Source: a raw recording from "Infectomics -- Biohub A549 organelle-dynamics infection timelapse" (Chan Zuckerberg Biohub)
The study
A collection of live A549 human lung adenocarcinoma cells carrying fluorescent reporters, filmed in 3D on Mantis, a correlative label-free and light-sheet microscope, to follow organelles with and without flavivirus. With this marker there are 45 Zika fields (MOI 5, five wells) and 9 uninfected fields (one well).

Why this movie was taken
It is one of the Zika (MOI 5) fields, not selected for what it shows. Left: fluorescence, green = SEC61B (endoplasmic reticulum), magenta = pAL17 (viral infection reporter). The record does not explain how pAL17 works; in general, such sensors are anchored in the endoplasmic reticulum and move into the nucleus once cut by the viral protease. Right: label-free phase of the same field, one plane. 57 frames, 30 min apart, 5 to 33 h after infection (taking the archive's hours post perturbation as the first frame); 0.260 µm per pixel. Nine frames are empty in the archive and shown black. Fluorescence is a projection that may not span the full cell depth, shown with gamma 0.7 and fixed contrast; bright parts may saturate. Bleaching, drift and focus are uncorrected. Fields of one well may overlap.

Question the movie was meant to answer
Do the endoplasmic reticulum, the reporter's location and brightness, and cell shape change over time after Zika virus is added, and if so when and in which cells?

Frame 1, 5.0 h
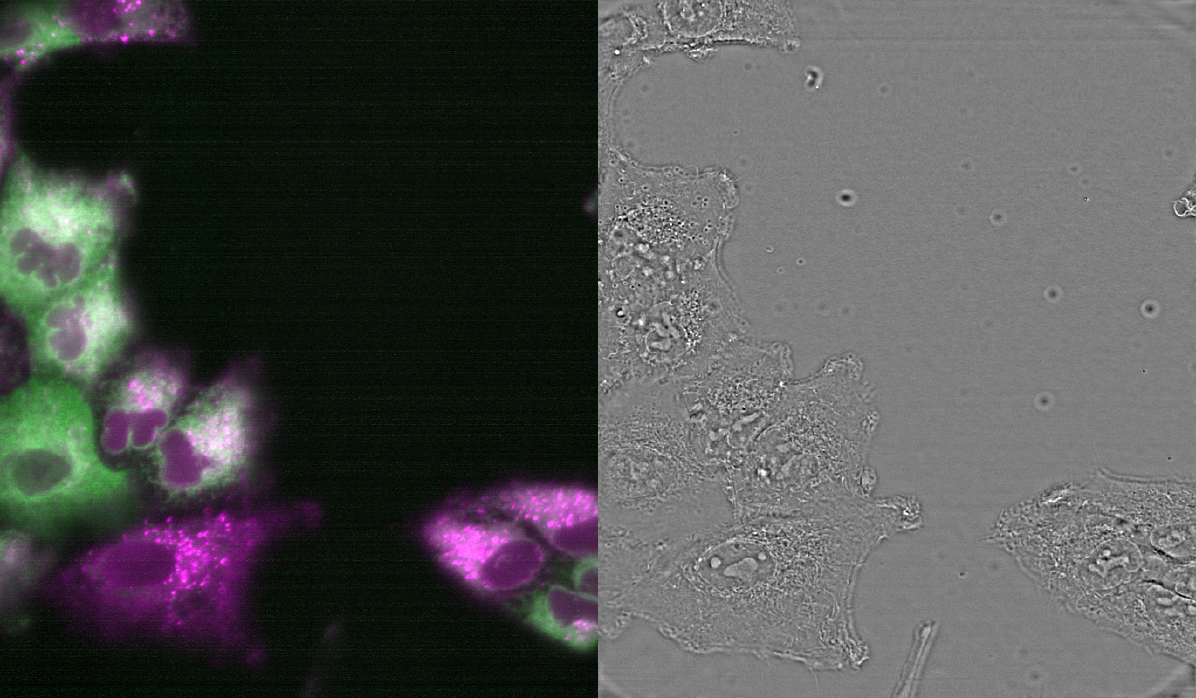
These A549 lung epithelial cells are in small spread islands, with ruffled free margins facing bare substrate. Their endoplasmic reticulum, marked by the translocon subunit SEC61B, is continuous with the nuclear envelope and normally folds new secretory and membrane proteins. Zika translates its polyprotein on this membrane, partly cuts it with its NS2B-3 protease, and in other work remodels the membrane into replication vesicles. pAL17 probably reports that protease by releasing a fluorescent fragment to the nucleus, so the test is which cells shift it there, and whether their reticulum and shape change with it.

At 5 h the reticulum looks largely ordinary: SEC61B rims the nuclei, thickens beside them and thins into a peripheral mesh. Expression is uneven; one spread cell has pAL17 but almost no visible SEC61B. Its bright perinuclear puncta may be lysosomes or reporter aggregates.

Several nuclei already contain pAL17, most clearly the paired lobes and the indented nucleus in the middle of the island. This is early for abundant viral protease, so background leakage or high expression is as plausible as infection. The lobed nuclei may likewise predate the virus. Each cell must therefore be judged against its own starting state.

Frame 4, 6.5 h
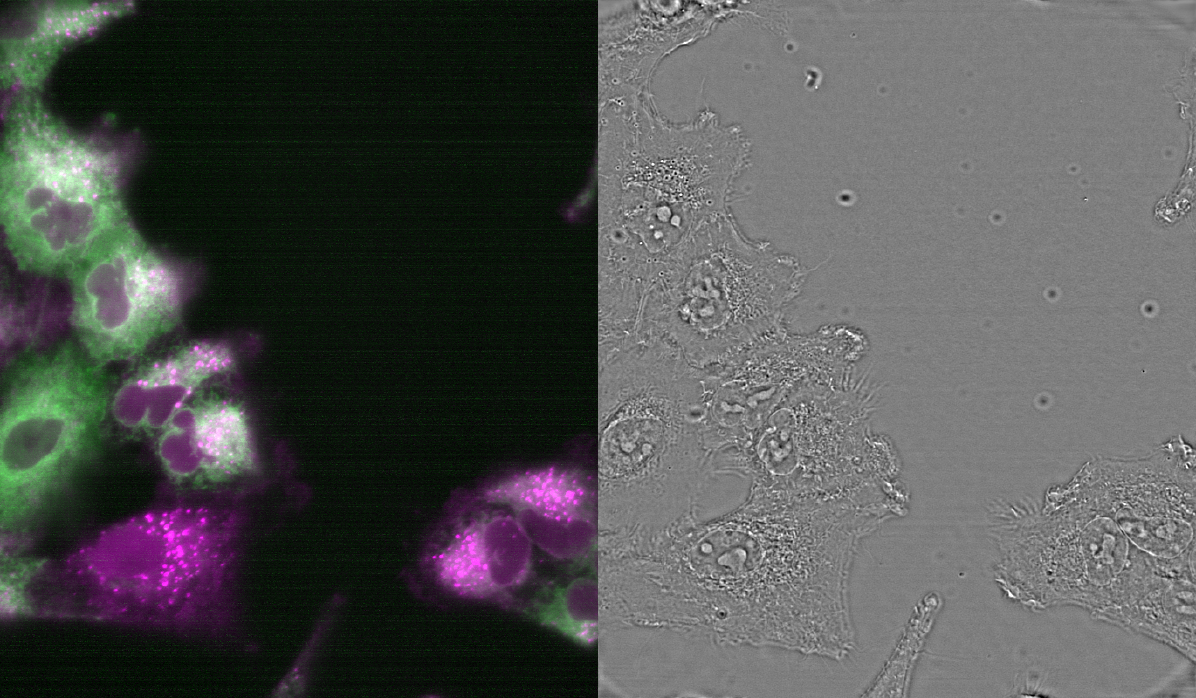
The cells are mainly migrating and remodelling their margins, with no clear pAL17 switch yet. Ruffles that contain SEC61B signal lift from the two upper cells at 5.5 h and are gone or displaced by 6 h. Such rapid turnover suggests actin-driven protrusion and retraction rather than virus-induced loss of cytoplasm. The second cell's nucleus advances toward the free margin, while fine fibres, probably adhesive retraction fibres, remain where edges of the central and neighbouring islands pull back. A gap also opens above the SEC61B-poor cell.

The two central cells draw their reticulum into compact perinuclear masses with frayed edges, and the indented nucleus becomes more clearly lobed. Contraction and changing forces on the nucleus could explain both, though early viral remodelling is possible. Their pAL17 puncta are more distinct, consistent with trafficking or aggregation, but focus also affects this. Nuclei already rich in pAL17 remain so, and the SEC61B-bright cell's nucleus stays low, so protease activation is not shown.

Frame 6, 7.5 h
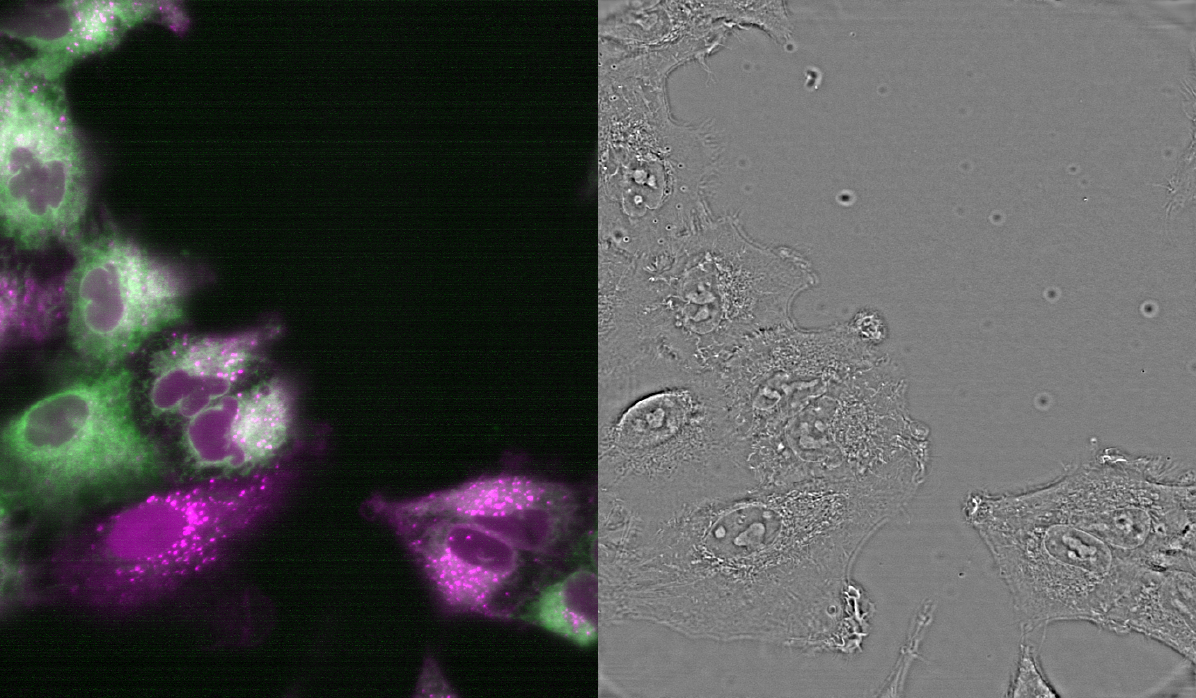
The cells are still mainly crawling and pulling on one another, and one may be starting to shift its reporter. The SEC61B-bright cell and its nucleus move toward the central pair, and the gap above the SEC61B-poor cell closes, so that opening was transient remodelling, not lasting retraction. The uppermost cells' SEC61B-rich bodies draw apart, while the neighbouring island extends a pointed process toward the central one.

In the lower central cell, the nucleus changes its lobes within half an hour and ends up curved around the dense SEC61B mass. This mass probably surrounds the centrosome and Golgi, where cytoskeletal forces could indent a soft nucleus; a viral replication compartment remains possible, but the shape alone cannot show it.

The SEC61B-poor cell elongates, and its nucleus now stands out more from its cytoplasm in pAL17. This could be early cleavage, but cell thickness or focus could also explain it, so it needs to persist. The SEC61B-bright cell's nucleus stays low in pAL17.

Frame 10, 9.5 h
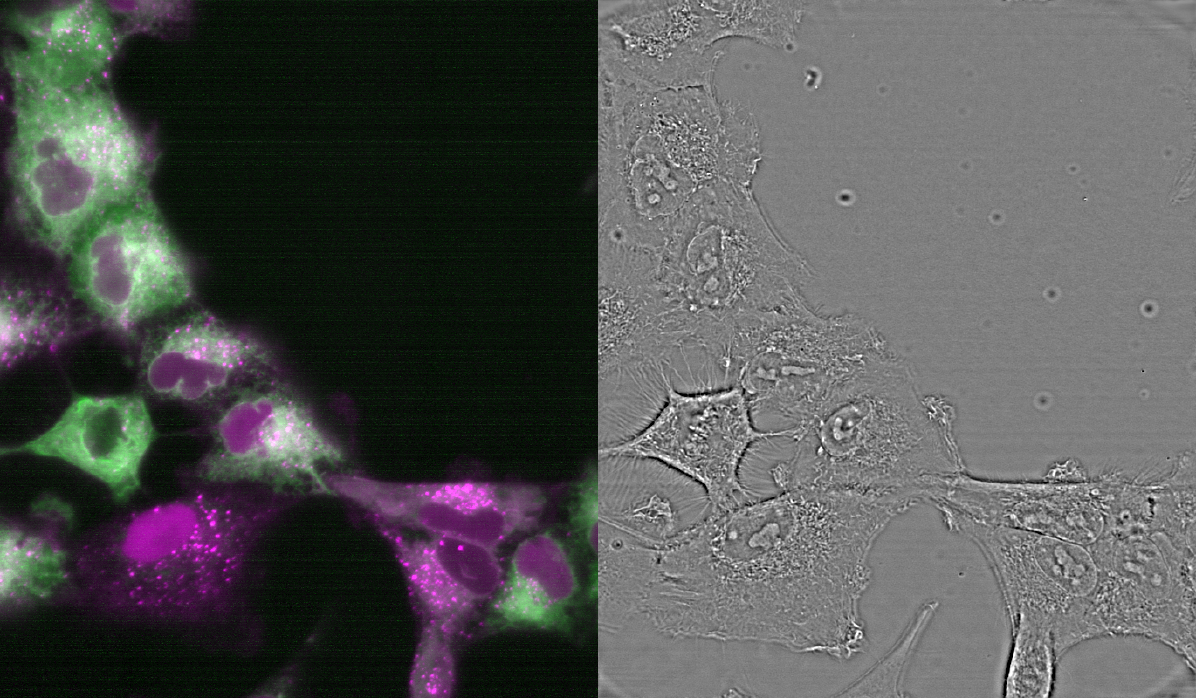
The SEC61B-bright cell abruptly contracts: still broad and flat at 8.5 h, by 9.5 h it is a compact star tethered by retraction fibres. Its reticulum is concentrated around a darker nuclear region, so any nuclear pAL17 has fallen rather than accumulated. Mitotic entry is plausible, since envelope breakdown would release nuclear reporter, but no chromosomes or spindle are visible. Stress or early death could also cause the contraction; the reporter does not implicate viral protease here.

The SEC61B-poor cell is the best candidate for reporter cleavage. Its nucleus has stayed prominent since 7.5 h and now clearly exceeds a dimmer cytoplasm, while its puncta spread out. That persistence favours import of a cut fragment, although cell flattening could contribute.

The lower central cell moves away from its partner toward the neighbouring island. That island's tip approaches at 8 h, withdraws by 8.5 h, then meets the central island by 9.5 h along a straight, probably tensed edge. The central and uppermost nuclei remain lobed, with no clear pAL17 gain.

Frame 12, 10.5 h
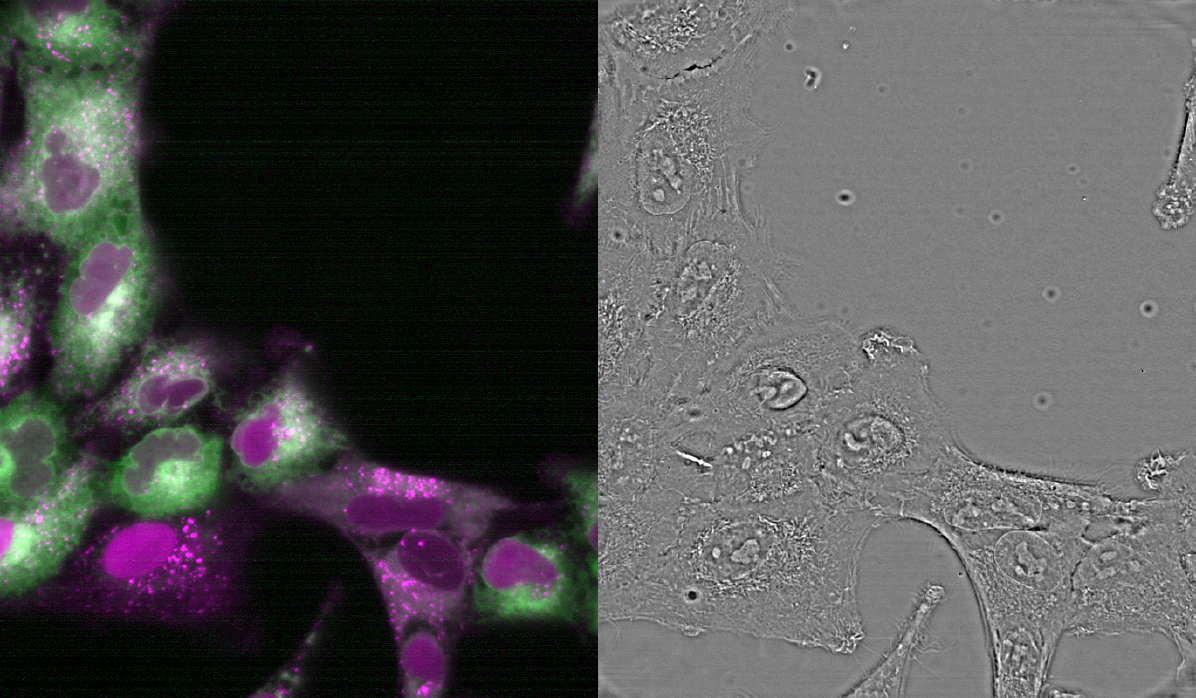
The SEC61B-bright cell has divided, which settles the question left at 9.5 h: its contraction was mitotic, not stress or death. By 10 h two similarly SEC61B-bright cells, each with a small nucleus, lie where the single star had been, and by 10.5 h both have spread. A short refractile rod between them is probably the midbody of the remaining bridge. The retraction fibres likely guided this respreading.

Both daughters rebuild a SEC61B-lined envelope around nuclei that enlarge and become lobed within half an hour, one curving around a dense reticulum mass. Lobing can therefore arise during mitotic exit and is weak evidence of infection. Their nuclei contain little pAL17, so neither shows protease activity.

The SEC61B-poor cell keeps its strongly pAL17-rich nucleus, while its puncta cluster beside it. The upper central cell's nucleus becomes smaller and deeply folded without clear pAL17 gain, probably under mechanical compression. The two islands now share a broader contact.

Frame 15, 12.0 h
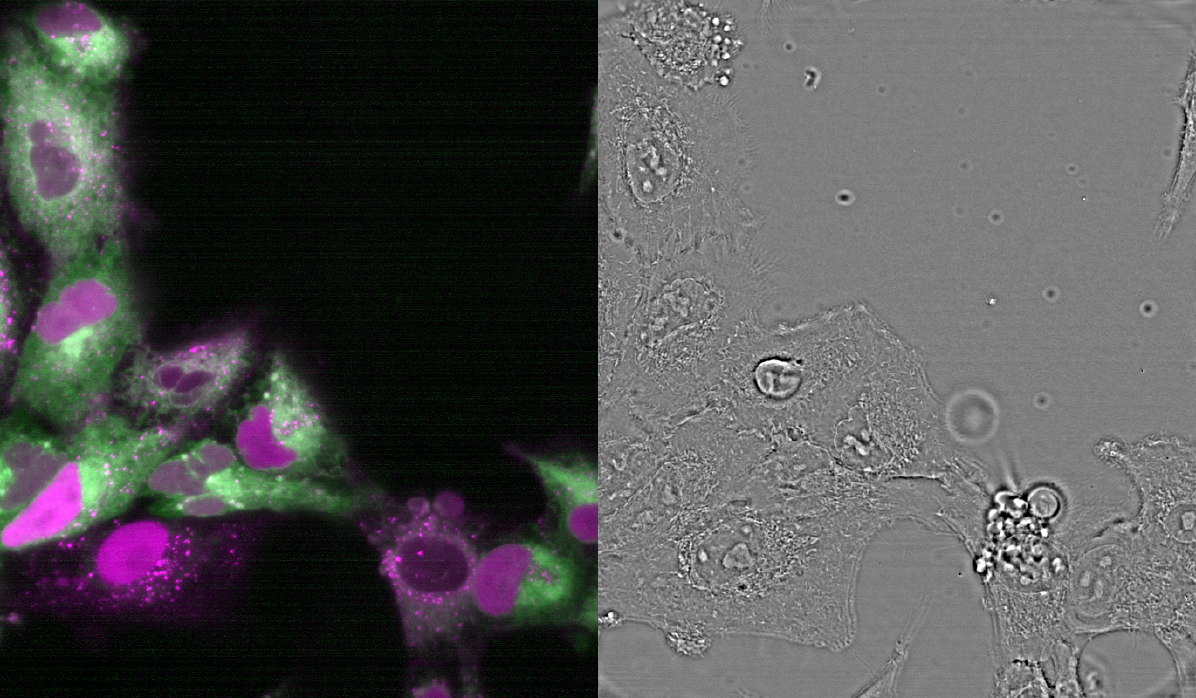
The cells now diverge. One dies, while another probably begins cleaving its reporter. The pAL17-rich cell bridging the islands is still stretched at 11 h, but by 11.5 h it has collapsed into a cluster of blebs beside a large spherical bubble. Such rapid blebbing suggests apoptosis, probably through actomyosin contraction and membrane detachment. Its nucleus held less pAL17 than its cytoplasm beforehand, so protease activity did not visibly precede death. The dark-nucleus cell pressed against it survives.

The second-from-top cell along the free edge gains nuclear pAL17, by about half since 10.5 h, as the SEC61B-rich mass beside its nucleus loses overlapping pAL17. This opposite change favours release of reporter from the reticulum better than thickness or focus would, but needs to persist. At the left margin, next to the SEC61B-poor cell, another cell slides into view with an intensely pAL17-rich nucleus; it was already rich, so its switch time is unknown.

The daughter near the SEC61B-poor cell elongates, and SEC61B-lined clefts divide its nucleus into apparently separate lobes, possibly after faulty chromosome segregation. Both daughters remain far dimmer in nuclear pAL17 than the switching cells, and the upper central nucleus remains dimmer than its surrounding reticulum despite deep folding, so nuclear shape and reporter activation remain uncoupled.

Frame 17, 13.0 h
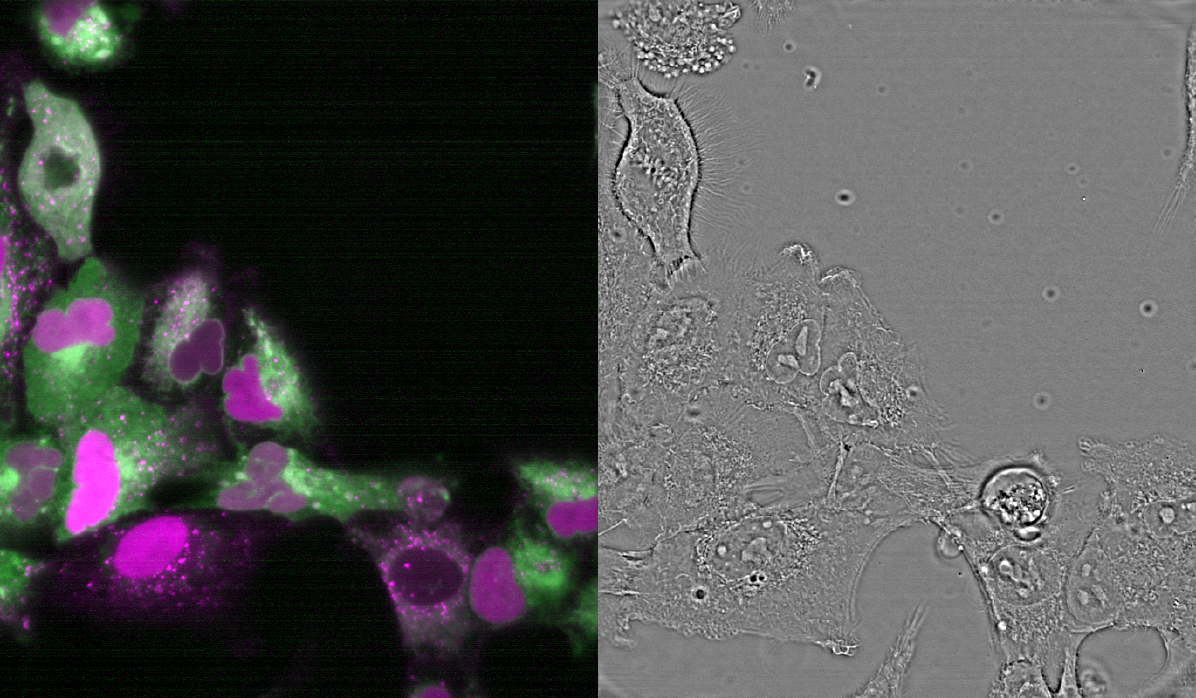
A cell at the free edge has probably entered mitosis. Still broad at 12.5 h, by 13 h it is a spindle tethered by many retraction fibres. pAL17 no longer fills its nucleus; SEC61B and pAL17 surround a small, ragged dark zone, as expected if the envelope had opened and chromosomes excluded the reticulum. Visible daughters would confirm this.

Just below it, the candidate switching cell keeps its pAL17-rich nucleus and SEC61B-rich, pAL17-poor cytoplasm, strengthening the case for reporter cleavage. The upper central nucleus, inside a refractile sphere at 12 h, expands into two smooth lobes by 12.5 h. This supports reversible compression, still without pAL17 gain. The elongated daughter's lobes now abut along SEC61B-lined folds, weakening the case for faulty segregation.

The dead bridging cell's blebs condense into a compact refractile body that holds a few pAL17 fragments and no recognisable nucleus. Its former neighbour in the same island, also rich in pAL17, keeps an intact, dark nucleus with nucleoli directly beside the remains. Death was therefore confined to one cell and did not spread to the cell touching it.

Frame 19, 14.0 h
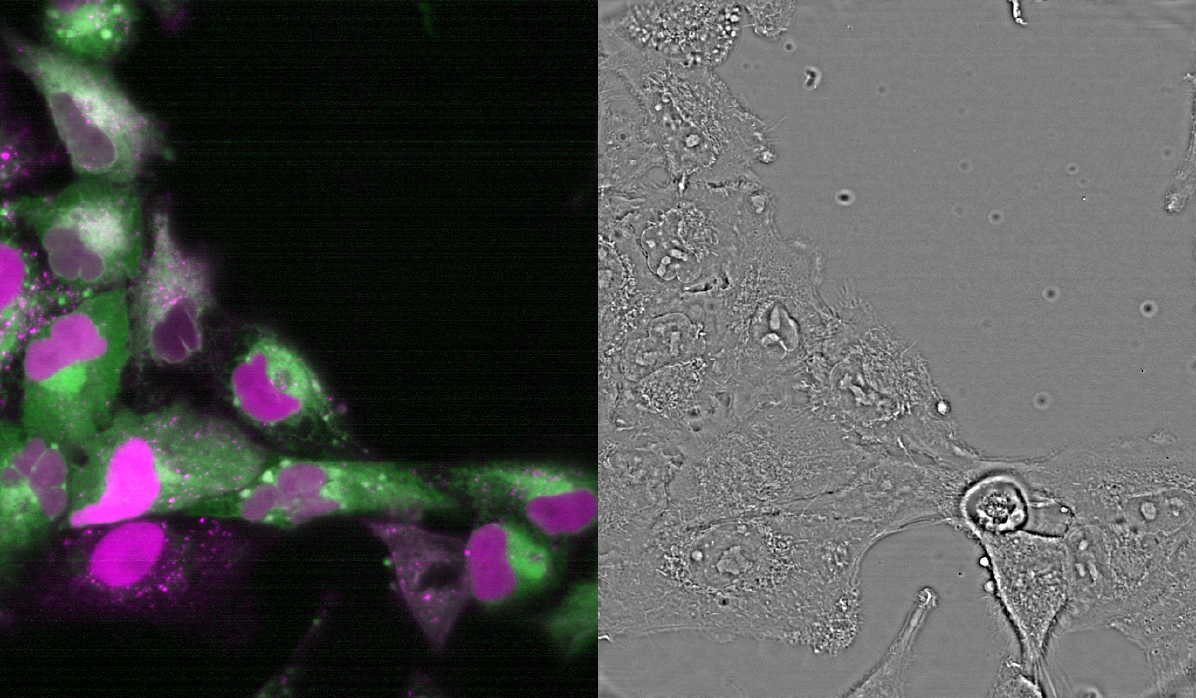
The suspected mitosis at the free edge is now confirmed. By 13.5 h two similarly labelled daughters have replaced the spindle-shaped cell, and by 14 h both have flattened, with SEC61B-rimmed nuclei. Their nuclei regain modest pAL17, consistent with import through rebuilt envelopes, but the reticulum still holds much of the reporter, so strong cleavage is not evident. The lower daughter's nucleus becomes lobed within half an hour, as in the earlier division.

The survivor beside the corpse, smooth-nucleated at 13.5 h, contracts to a tapered wedge with a small, irregular dark zone by 14 h. Mitotic entry is likely, though stress or nuclear compression could look similar.

The lower central cell becomes a second probable switcher: its nucleus stays pAL17-rich while the adjoining reticulum loses overlapping pAL17 and SEC61B stands out as a dense ring around a dimmer core. A viral membrane compartment is possible, but so is reticulum encircling the centrosome and Golgi. Its neighbour stays pAL17-low, so any activation is cell-by-cell. The earlier candidate keeps its pattern.

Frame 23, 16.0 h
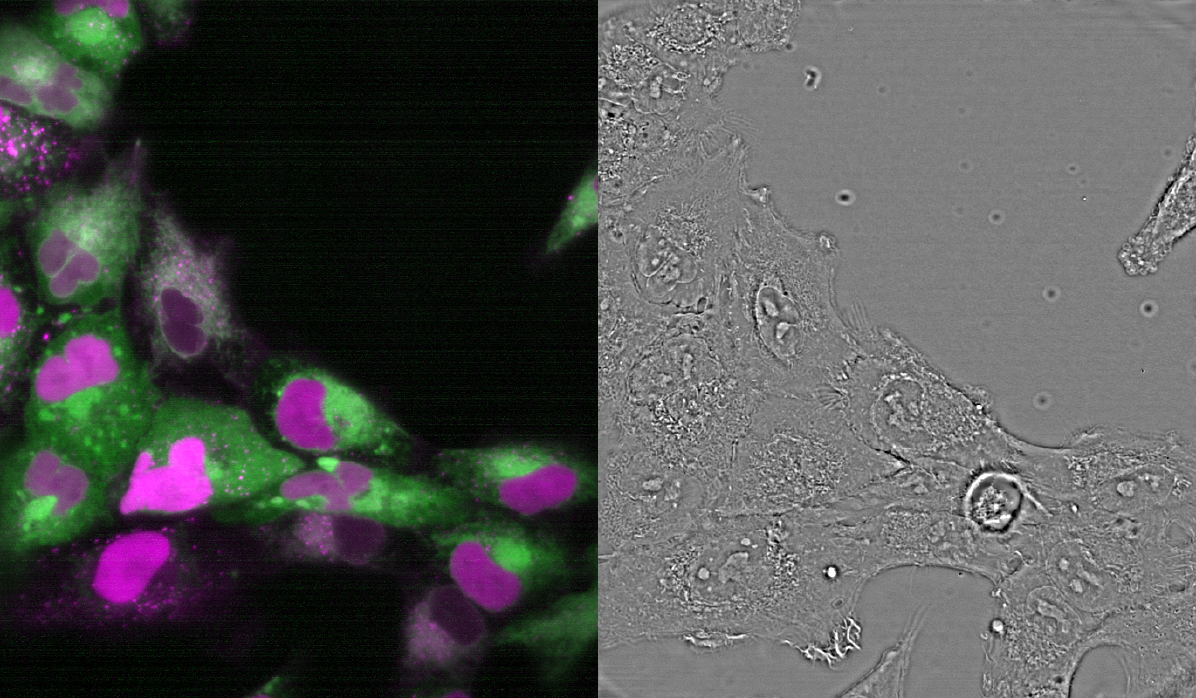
The survivor beside the corpse has divided, confirming mitosis rather than stress. Two pAL17-containing daughters are apart by 14.5 h, one beneath the elongated cell and one toward the lower edge, and both flatten by 16 h. Their nuclei enlarge but stay darker than their cytoplasm, so rebuilt envelopes do not by themselves make nuclei pAL17-rich and neither daughter shows cleavage.

The two daughters of the SEC61B-bright cell behave differently. Their nuclear pAL17, low after division, is now about 1.7 times its 10.5 to 11 h level in each and exceeds the surrounding cytoplasm. Slow import continues long after the envelope re-formed, so early cleavage is plausible.

The lower central cell keeps its pAL17-rich nucleus, which fills out as the dim core inside the SEC61B ring shrinks. That plasticity fits a centrosomal or Golgi region at least as well as a stable viral compartment. In the earlier candidate, the compact SEC61B mass shrinks while bright spots scatter through the cytoplasm by 16 h, perhaps infection-linked reticulum remodelling. Just above the SEC61B-poor cell, a third candidate loses diffuse cytoplasmic pAL17 around an intensely labelled nucleus. Cleavage is plausible, but that nucleus probably saturates, hiding any gain. The upper central nucleus stays pAL17-low.

